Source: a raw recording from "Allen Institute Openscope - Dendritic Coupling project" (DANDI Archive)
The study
The project records apical dendrites and cell bodies of cortical pyramidal neurons in awake mice, to test competing predictive coding proposals about how dendrite-soma coupling depends on the match between visual input and prediction. Mice were habituated to Gabor-patch sequences and natural movies whose patterns were violated in later sessions.

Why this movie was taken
It is one excerpt of many recordings, not chosen for its content. Head-fixed male mouse 631188 (Rbp4-Cre;Camk2a-tTA;Ai93, 149 days), anteromedial visual area. Layer 5 pyramidal neurons express GCaMP6f (brighter when calcium rises with activity). Two planes were imaged simultaneously by two-photon: left, nominal 20 µm, aimed at apical dendrites; right, nominal 300 µm, aimed at cell bodies. Bright cells can ghost at the same spot in the other panel. The clip runs 0 to 44.41 s in 160 frames, about 0.28 s apart, each averaging three raw frames (10.7 Hz), so fast events are blurred. Gabor sequences repeat every 1.5 s throughout; pattern-violating ones run at 7.9-10.6 and 30.4-33.1 s. Recorded running speed is 0. The authors motion-corrected and denoised the data; contrast is fixed separately per panel (gamma 0.7). Scale unknown; the picture may be rotated or mirrored.

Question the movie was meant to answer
How does activity in each plane vary over time, and does it relate to regular or pattern-violating sequences or between planes?

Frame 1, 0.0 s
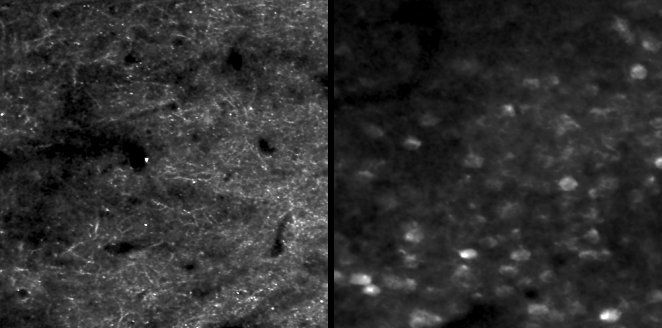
These layer 5 pyramidal neurons span the cortical depth. Each sends an apical dendrite up to layer 1, where its branches form a tuft, while its cell body lies far below. From other work, the tuft receives much of the long-range feedback and the basal and perisomatic dendrites receive more feedforward and local input. Back-propagating spikes and dendritic calcium spikes can couple the two compartments. Both open voltage-gated calcium channels, and GCaMP6f reports the calcium with a decay of several hundred milliseconds. The experiment asks whether violating a learned Gabor sequence changes tuft and somatic activity, together or separately.

In the shallow plane, fine processes and puncta form a dense mesh, probably cut tuft branches and perhaps some axons, interrupted by unlabelled gaps that are most likely blood vessels. In the deep plane, most cell bodies are dim, some with darker centres as expected when GCaMP stays out of the nucleus, while a few are much brighter and filled. Those few may be firing, or may have high resting calcium or heavy indicator expression; one frame cannot separate these. The mouse is stationary, and no tuft branch can yet be matched to a soma. This is therefore a baseline, before the first violation at 7.9 s.

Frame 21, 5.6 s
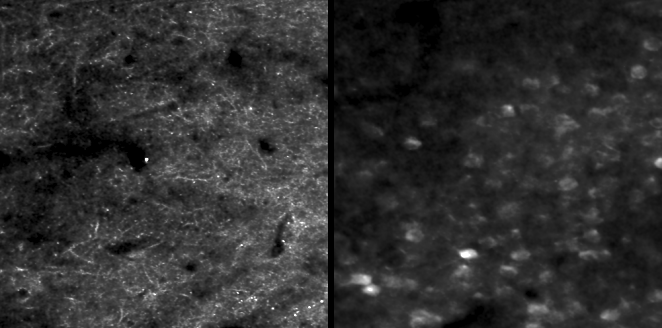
During the regular sequences, different layer 5 neurons become active briefly and at different times. At about 2.0 s, two neighbouring somata brighten sharply, one revealing the stubs of its proximal dendrites, while a few other cells rise more weakly. Most of this signal is gone by 2.8 s. Another soma peaks near 3.6 s with its nucleus still darker, and one far across the field peaks near 4.7 s. These transients probably reflect short spike bursts opening calcium channels, followed by calcium extrusion and indicator decay.

The early bright cells can now be partly sorted: several dim, including one near the lower edge, so they were probably recently active. Three stay bright, suggesting high resting calcium, strong expression or sustained firing.

In the tuft plane, small clusters of puncta brighten briefly, one near a vessel at about 3.6 s, without a general rise. That coincides with a somatic transient, but one match cannot show coupling. With no violation yet, this is the ongoing variability against which responses must be judged.

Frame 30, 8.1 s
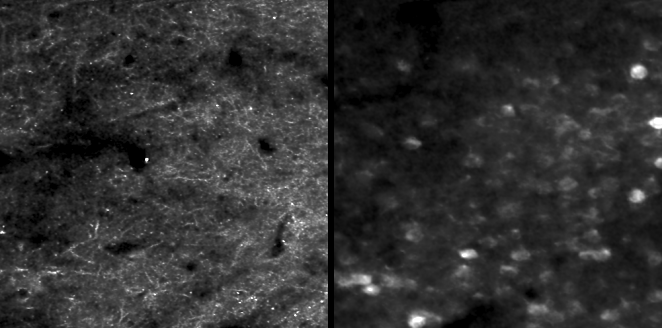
Several layer 5 neurons fire in overlapping succession, and the first do so before the violating sequences begin. After a quiet stretch to 6.7 s, a soma beside the lower vessel, silent until now, and another across the field begin to rise at 7.0 s and are bright by 7.3 s. Two more somata on the same side as the latter first rise in the 7.8 s frame and strengthen by 8.1 s. That frame's averaging may straddle the 7.9 s start, so these two cannot be placed before or after it. In a related V1 study only the fourth image of a violating sequence was changed [PMC10860604]; if so here, nothing unexpected appears until about 8.8 s and none of these onsets is a violation response.

At 7.3 s, separate tuft segments also light up, including one extended branch. A pair of segments elsewhere starts at 7.0 s, whereas a group on either side of the position above the vessel soma rises and falls with that soma. Lighting along a branch suits a dendritic spike or back-propagating spikes better than isolated synaptic input. That group is plausibly this neuron's tuft, although no trunk is traced and a spot directly above the soma could be a ghost. Most fade by 7.8 to 8.1 s as other segments on the opposite side brighten.

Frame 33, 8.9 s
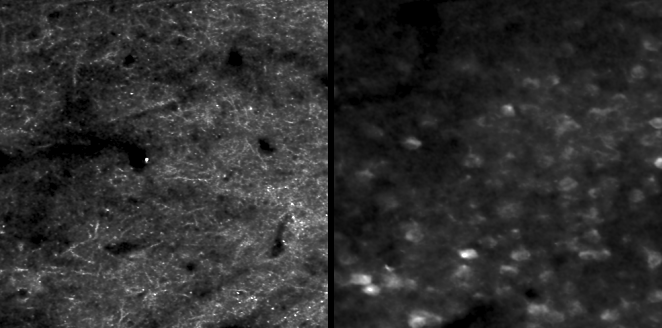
Several recently active layer 5 neurons now stop firing, or fire much less, while the violating sequences run. The three somata along one side that were bright at 8.1 s dim smoothly through 8.9 s, as does the soma beside the lower vessel. This steady fall fits calcium clearance and indicator decay without much new spiking. A persistently bright neuron at the same edge does not dim, so the decline is not a focus shift. Two other somata rise briefly at 8.4 s, one at that edge, and a thin process beside the persistently bright pair lights up at 8.7 s. There is no general, sustained excitation of these cell bodies, but if only the fourth image breaks the pattern, as in a related study [PMC10860604], the first unexpected image would have appeared only at about 8.8 s, so this interval mostly precedes it.

In the tuft plane, a compact group of puncta near the vessel by the same edge brightens at 8.7 s and is still visible at 8.9 s, while the prominent somata fade. This probably reflects local dendritic activity, or tuft branches of a neuron whose soma is unidentified or outside the field; axonal boutons are also possible. One event cannot establish a response or decoupling.

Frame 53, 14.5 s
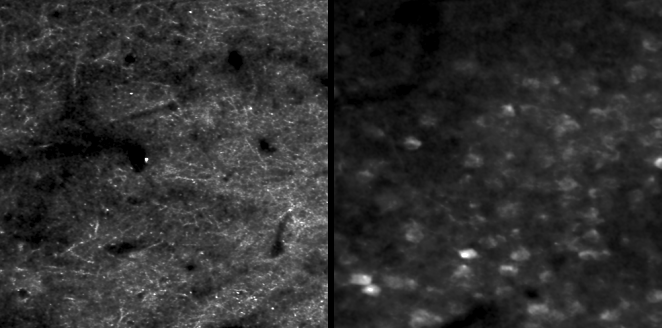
Population activity stays sparse, with one layer 5 neuron now firing in three separate episodes. Its soma rises at 9.2 s, is nearly back down by 10.3 s, is bright again at 10.9 s, falls by 11.7 s, and peaks a third time at 12.6 s with a proximal dendrite visible before fading to near its starting level at 14.5 s. Three spike bursts, each followed by calcium clearance, fit best. The first two fall within the violating sequences or at their end and the third well after, so the firing is not specific to the violation. Onsets are about 1.5 and 1.7 s apart, close to the 1.5 s sequence period, and each comes near the end of a sequence or in the following blank. That suggests timing by the stimulus, which three events cannot settle. A second soma brightens strongly at 11.2 to 11.5 s, between two of those bursts, and two others rise briefly at 11.5 to 11.7 s, so these cells are not simply driven together.

In the tuft plane, the puncta by the vessel have faded. At 12.6 s a thick branch at the lower edge lights up along its length and is gone by 13.1 s, probably from a dendritic or back-propagating spike. It coincides with the third somatic burst but lies far across the field and stays dark during the first two, so shared identity is unlikely. The persistently bright somata barely change, favouring high resting calcium or strong expression.

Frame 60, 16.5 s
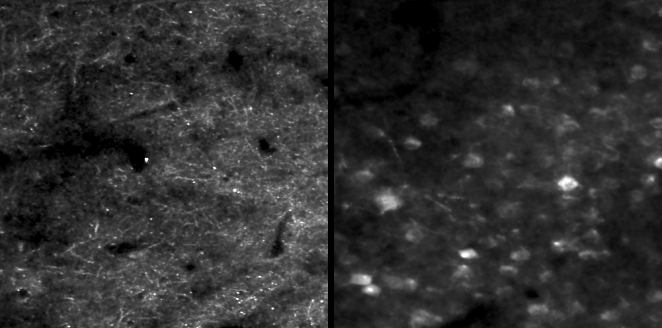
After a quiet second, two widely separated layer 5 neurons fire strongly during regular sequences, nearly 6 s after the violation ended, so large, nearly coincident responses do not require one. One large soma starts rising at 15.9 s and is bright by 16.5 s. Thin processes on two sides of it light up with it, are strongest at 16.2 s and have lost about two thirds of their signal by 16.8 s, when the soma still keeps most of its own. They are probably its dendrites, invaded by back-propagating spikes; thin dendrites load and clear calcium faster than a bulky soma because of their high surface-to-volume ratio. The second soma rises mainly from 16.2 to 16.5 s, and a smaller one below it joins last.

In the tuft plane, a few puncta brighten between 15.9 and 16.5 s, the most prominent almost directly above the second soma and rising in the same frames. Apical dendrites usually ascend nearly vertically, so a shared neuron is possible, but a single punctum is weak evidence: it could be a crossing branch or axon of another cell, a ghost is not excluded, and the connecting trunk is unseen.

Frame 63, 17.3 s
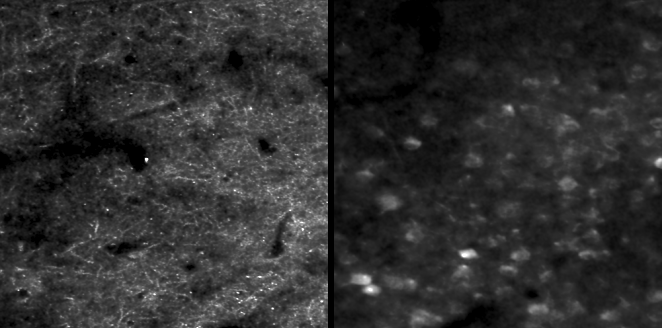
The burst ends as a short relay: three more layer 5 neurons peak just as the first pair begins to recover, again during regular sequences. Two of these somata lie near the large one and a third beside the persistently bright pair. All brighten from 16.5 to 16.8 s, have lost about half their signal by 17.0 s and are near their starting level by 17.3 s, as expected from brief spike bursts. One is the neuron that burst repeatedly around 9 to 13 s. The relay could reflect recurrent excitation or shared drive reaching cells at slightly different times; the sampling cannot tell these apart.

The large soma declines gradually, while its presumed dendrites have lost most of their signal by 16.8 s, supporting faster clearance in thin processes. The second soma falls faster than the large one, losing over 40% of its rise by 16.8 s and three quarters by 17.0 s, so it probably fired a shorter burst. The small structure below it holds its level to 16.8 s before dropping.

In the tuft plane, the punctum above the second soma fades more slowly than that soma, keeping nearly half its rise at 17.3 s. A thin tuft branch of the same cell should clear at least as fast, so this weakens the match and argues against a simple ghost. A branch in the lower corner is brightest at 16.8 s and then dims, without an identifiable soma.

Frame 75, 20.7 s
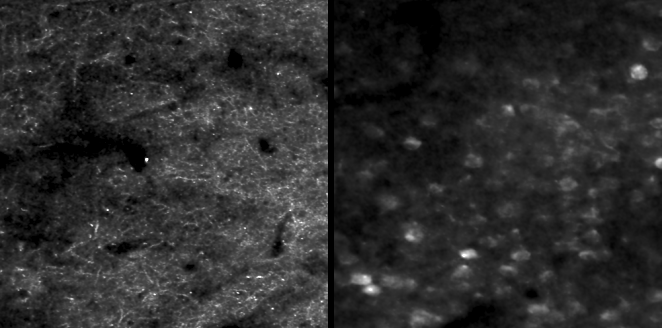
Layer 5 firing stays sparse during the regular sequences, with one neuron firing twice. Its soma, dim with a darker nucleus at 17.9 s, is bright by 18.4 to 18.7 s, decays to nearly its starting level by 19.6 to 20.1 s, and is bright again at 20.7 s. The smooth fall and abrupt return fit two spike bursts separated by calcium clearance. Their spacing of about 2.3 s does not match the 1.5 s sequence period, so these two bursts alone give no support for simple locking. A few other somata also fire, the strongest beside the persistently bright pair at 18.4 s, and are largely back down by 19.3 s; another rises at 20.4 s.

In the tuft plane, extended segments flash in two steps along the lower edge. One set, far from the corner, is lit at 18.7 and 19.0 s and nearly gone by 19.6 s. A branch in the lower corner joins only at 19.0 s, peaks to 19.3 s and is still faintly lit at 19.6 s. Such signals suit dendritic or back-propagating spikes, and the different time courses point to at least two tufts rather than one wide one. The soma beside the bright pair was already falling when the first set lit, and only a weak rise appears in a soma cut off at the lower edge. The parent somata may lie outside the field, or the spikes may have stayed dendritic.

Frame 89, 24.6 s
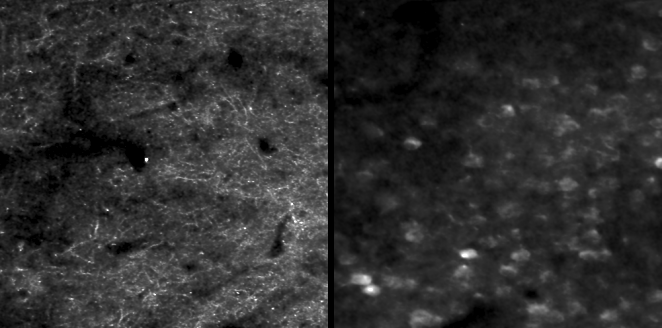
Layer 5 firing stays sparse and passes from cell to cell during the regular sequences. The brightest soma at 20.7 s dims by 21.2 s and is near its resting level by 22.1 s, fitting calcium clearance after a burst. A soma in the lower cluster then brightens at 22.1 s and is back down by 22.6 s. At 22.6 s a compact spot beside the persistently bright edge cell flares and largely fades by 23.2 s. It is smaller than the somata, so it is probably the apical trunk of a deeper neuron crossing this plane, carrying back-propagating spikes or a dendritic calcium spike.

In the tuft plane, the lower-corner puncta active at 20.7 s dim, and some are bright again at 22.1 s. At 24.0 s two branches and a cluster beside the elongated vessel flash, fading by 24.6 s. A soma next to a steady neighbour brightens and fades over the same frames, but it is laterally offset, so coupling and coincidence remain equally possible.

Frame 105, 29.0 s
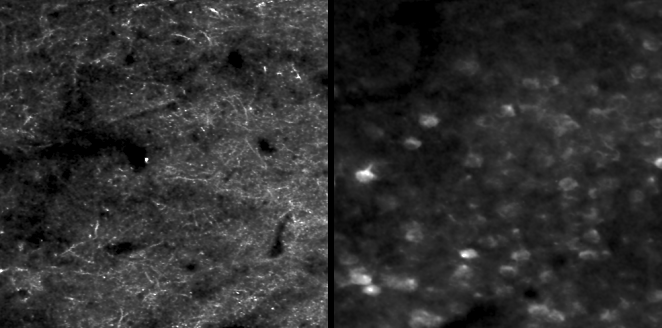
One layer 5 neuron fires two strong, separate bursts during regular sequences, but the tuft flashes near each of them do not keep time with it. Its soma brightens at 25.7 s, is bright with a proximal dendrite at 26.0 s, is nearly at baseline by 26.8 s, and is equally bright again at 29.0 s. It is the neuron that burst repeatedly around 9 to 13 s, and all eight of its bursts so far began 1.1 to 1.5 s after a sequence started, around the blank. That regularity makes stimulus-timed firing likely in this cell.

In the tuft plane, a forked branch and a long segment appear faintly at 26.0 s and peak at 26.3 s. A different soma, lying almost beneath the long segment, follows the same course, faint at 26.0 s and brightest at 26.3 s, and keeps about half its rise at 26.8 s when the branches are nearly dark. This is the best tuft-soma match so far, with faster decay in the thin processes. Other somata take brief turns at 27.1 to 27.7 s.

At 28.5 s separate segments along the upper edge and at both sides light up, two of them the pair seen at 7.0 to 7.3 s, and they are falling by 29.0 s, just when the repeating neuron and a neighbour fire. No bright soma accompanies their onset, so they probably belong to neurons outside the plane or field. All this precedes the second violating sequences at 30.4 s.

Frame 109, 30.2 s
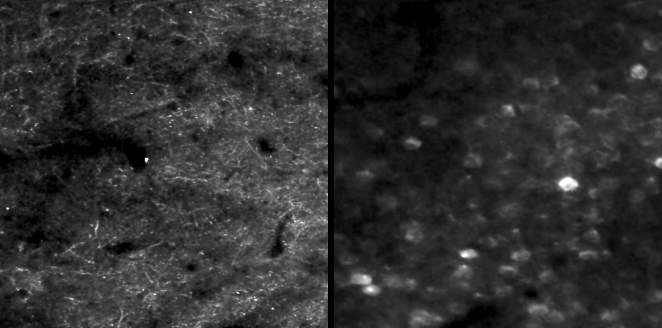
Activity passes to two other layer 5 neurons, and both start firing before the violating sequences at 30.4 s. The repeating neuron stays bright to 29.3 s, then drops sharply by 29.6 s and is near baseline by 30.2 s, so its second burst was brief. Its co-active neighbour fades over the same frames. Across the field, one soma begins rising faintly at 29.3 s, peaks near 29.9 s and has dimmed slightly by 30.2 s. Another, dim through 29.6 s, rises at 29.9 s and is much brighter at 30.2 s, suggesting continued spiking. If it stays bright after 30.4 s, that cannot simply be called a violation response. It is the second soma of the 16.5 s pair, and both bursts began about 0.9 to 1.0 s into a sequence.

In the tuft plane, the segments lit from 28.5 s have mostly faded by 29.6 s, and only isolated puncta brighten by 30.2 s. No extended branch accompanies the strong new somatic burst, and the punctum above this soma that flashed at 16.5 s stays dark although the soma is now at least as bright. That rules out a ghost and makes shared identity doubtful. Spikes may have failed to invade the tuft, as happens for about 40% of somatic events in V1 layer 5 neurons [PMC6974354], or its tuft may lie outside this thin plane.

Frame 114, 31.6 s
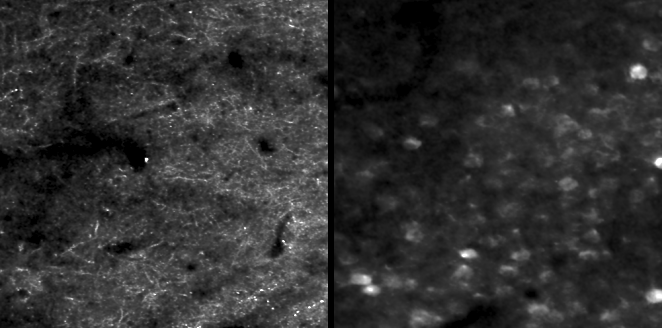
Three layer 5 neurons become active during the violating sequences, the first clear onsets after their start at 30.4 s. The strong burst from 30.2 s does not continue: that soma drops by 30.4 s and is near baseline by 31.0 s, so it was not prolonged. The other cell active beforehand also decays, then starts again at 31.3 s and is bright by 31.6 s, so it has fired a second burst. The edge neuron that is always bright strengthens from 31.0 s, and a lower soma on that edge rises steeply from 31.3 s. Of these, only the twice-firing cell was also active around 8 s. If only the fourth image breaks the pattern, as in a related study [PMC10860604], the unexpected image appears at about 31.3 s, so the edge neuron starts before it. The other two start with it or just after, which permits a response but leaves spontaneous firing possible.

In the tuft plane, a short branch offset from the edge neuron brightens at 31.0 to 31.3 s with that soma and is fading by 31.6 s. Its elongated shape and offset argue against a ghost, so it may belong to the neuron's tuft. Scattered puncta also brighten in the lower corner by 31.3 to 31.6 s, some nearly above the lower soma; that fits coupling or shared drive, though a ghost could contribute where they overlap.

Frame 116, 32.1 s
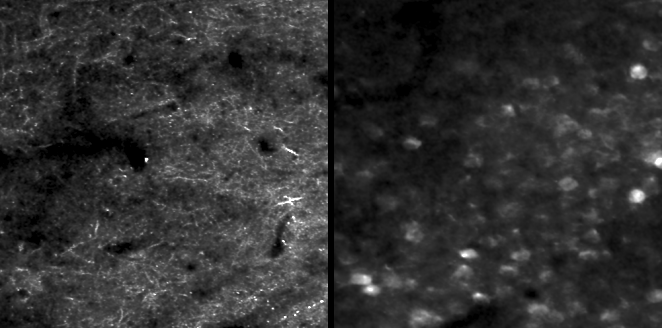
A layer 5 neuron fires strongly during the violating sequences, together with tuft branches that make a strong match. Its soma, barely visible at 31.6 s, rises faintly at 31.8 s and is very bright by 32.1 s. Crossing branches almost directly above it follow the same course, as do separate segments a short distance away. Their branched shape argues against a ghost of the rounded soma. One tuft loaded by back-propagating spikes or a dendritic calcium spike fits best, although the trunk is unseen and the sampling cannot show which compartment led. The same neuron burst more weakly at 8.1 and 27.4 s and these branches stayed dark, which also excludes a simple ghost and fits tuft invasion that depends on burst size; in V1, smaller somatic events are the ones that fail to reach the tuft [PMC6974354]. Firing at 27.4 s, during regular sequences, leaves a violation response unproven.

The lower edge soma meanwhile decays to near baseline, while many corner puncta stay bright. Thin dendrites should clear calcium faster, so those puncta probably belong at least partly to other cells or axons, weakening that earlier match. A soma beside the lower vessel begins firing by 32.1 s.

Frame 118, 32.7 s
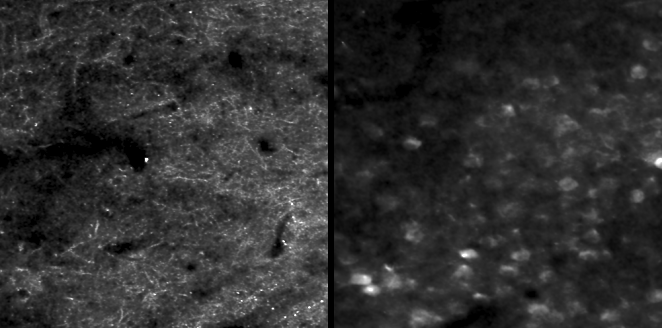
The bursts end while the violating sequences, which run to 33.1 s, are still playing, and the presumed tuft recovers in step with its soma. The soma that fired strongly at 32.1 s keeps about 60% of its rise at 32.4 s and about a fifth at 32.7 s, and the crossing branches almost above it keep about 70% and then a sixth. The separate segments nearby fall with them. The shared time course supports one neuron, whose spiking probably stopped in both compartments together, but here it gives no sign of faster clearance in the tuft.

The other bright soma on that side, which had fired twice, declines over the same frames, and the soma beside the lower vessel dims by 32.7 s. Any added drive does not sustain firing across these cells. Beside the steady bright pair, a thin process brightens at 32.4 s and is still lit at 32.7 s, probably a dendrite of an active neuron. The same process lit at 8.7 s, also during violating sequences, but two coincidences are too few to call it selective. Many corner puncta persist to 32.4 s.

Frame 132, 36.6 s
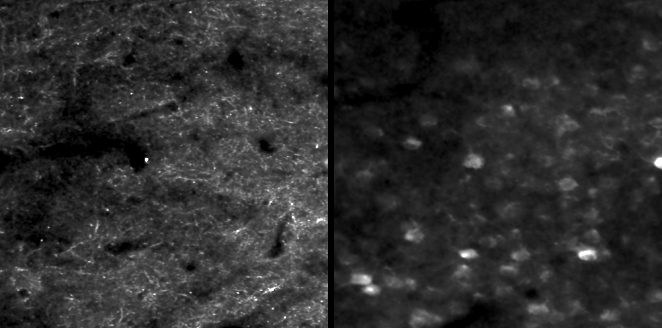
Layer 5 bursts continue, mostly one cell after another, after regular sequences resume at 33.1 s. First the field quietens: by 34.1 s the upper and lower somata near the edge have decayed, and most corner puncta have dimmed. The neuron that burst at 16.5 and 30.2 s then fires again at 34.6 s and is largely recovered by 35.2 s, consistent with a short burst.

At 34.9 to 35.2 s the persistently bright edge neuron surges and its thin dendrites light up, while a soma beside the bright pair fires at the same time. By 35.5 s the dendrites have lost most of their signal while the soma stays very bright for seconds, partly at the display ceiling. Either thin processes clear calcium faster, or spiking continues without invading them. High resting calcium or expression therefore does not mean this cell is silent. A tuft branch offset from the soma flashes with it, and it is the same branch that lit with this neuron at 31.0 to 31.3 s. A repeated match of one branch to one soma is the strongest evidence of shared identity so far. The bright spot exactly above the soma may be a ghost.

By 36.6 s two more distant somata fire. Branches near the elongated vessel and in the lower corner begin to brighten in the same frame, lying on several sides of the stronger of these somata. Such strong bursts during regular sequences argue against treating those within the violation as specific responses.

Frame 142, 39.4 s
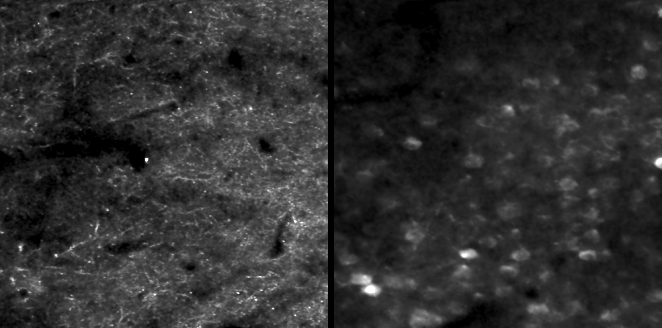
Layer 5 firing keeps moving between neurons during regular sequences, beginning with a strong burst that recruits many tuft branches. Of the two somata active at 36.6 s, one is nearly at rest by 37.1 s, while the other reaches its peak at 36.9 to 37.1 s and then decays through 38.5 s, so it probably spiked longer. At 36.9 s several tuft segments around the position above that soma, near the elongated vessel and toward the lower corner, reach their own peak. They started in the same frame as the soma, and most are nearly dark by 37.4 s while it is still bright. A widespread tuft event in this neuron fits well, with faster calcium clearance or briefer spiking in the thin branches. Segments well to the side cannot be ghosts, although one directly above the soma could be.

A small structure just below a steady soma flashes at 38.0 s and is mostly gone by 38.5 s; it could be a soma edge or a dendrite. A soma near the upper edge then peaks at 38.8 s with its nucleus darker, another in the upper corner at 39.1 s, and the first has largely faded by 39.4 s.

At 39.4 s the lower cell of the bright pair surges, so, like the edge neuron, it still fires bursts despite its high resting signal. Puncta and a branch around the position above this pair light up with it. Their offset and shape argue against a ghost, making a shared neuron plausible, but no trunk links them.

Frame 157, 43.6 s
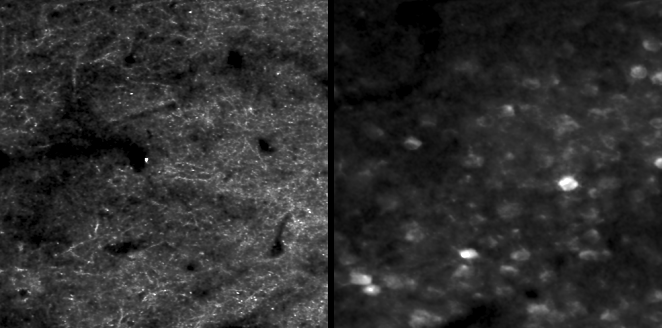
Layer 5 firing remains a shifting sequence of mostly separate bursts during regular sequences. The lower cell of the bright pair peaks with the puncta around it at 39.7 s, then declines slowly, whereas those puncta have lost more than half their signal by 39.9 s and are nearly dark by 40.2 s. This fits faster clearance in a thin tuft, but does not prove the match. A few somata rise weakly at 40.2 s.

At 41.6 s separate tuft segments in the middle of the upper field flash together. No soma is bright in that frame; one begins to rise and peaks at 41.9 to 42.2 s. It is the neuron matched to a forked branch at 26.3 s, but that branch stays dark during this weaker burst, so the new segments probably belong to other cells, while its own tuft was not detectably invaded.

After a brief burst at the upper edge at 43.0 s, a soma dim until then is intensely bright by 43.6 s, while two others near that edge rise. It is the neuron that burst at 16.5, 27.1, 30.2 and 34.6 s. All five of its main bursts began 0.9 to 1.0 s into a sequence, around the change from third to fourth image, so it is probably timed by the stimulus without needing a violation. Again no strong branch lights above it; its tuft may lie outside this plane, or spikes may not have invaded it. Lower-corner puncta flare at 40.2 s and then dim.

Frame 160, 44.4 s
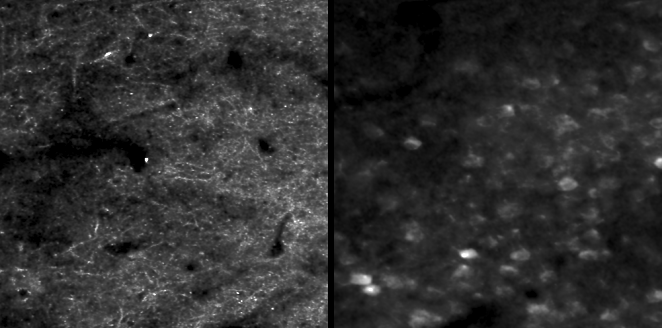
The last somatic bursts end and calcium clears, while a tuft event begins without a matching soma. The soma that was intensely bright at 43.6 s falls smoothly through 43.9 and 44.1 s, and its darker nucleus is distinguishable again by 44.4 s, as expected after one short burst. The two upper-edge somata lose most of their signal by 43.9 to 44.1 s, probably because they fired fewer spikes.

In the tuft plane, a short thick segment beside a small upper vessel and a separate punctum flare only at 44.4 s. No soma lights up beneath them, which argues against a ghost. The parent soma may lie outside this plane or field, or the event may be confined to the dendrite; in V1 layer 5 neurons almost all tuft events had a somatic partner [PMC6974354], which favours a soma outside view. The clip ends too soon to tell.

Overall, activity in both planes is sparse and brief. Several tuft-soma matches are plausible, one of them repeated, but no trunk is traced. A few neurons that burst repeatedly do so at consistent moments of the 1.5 s sequence, whereas the two violations show no consistent response distinguishable from ongoing firing.

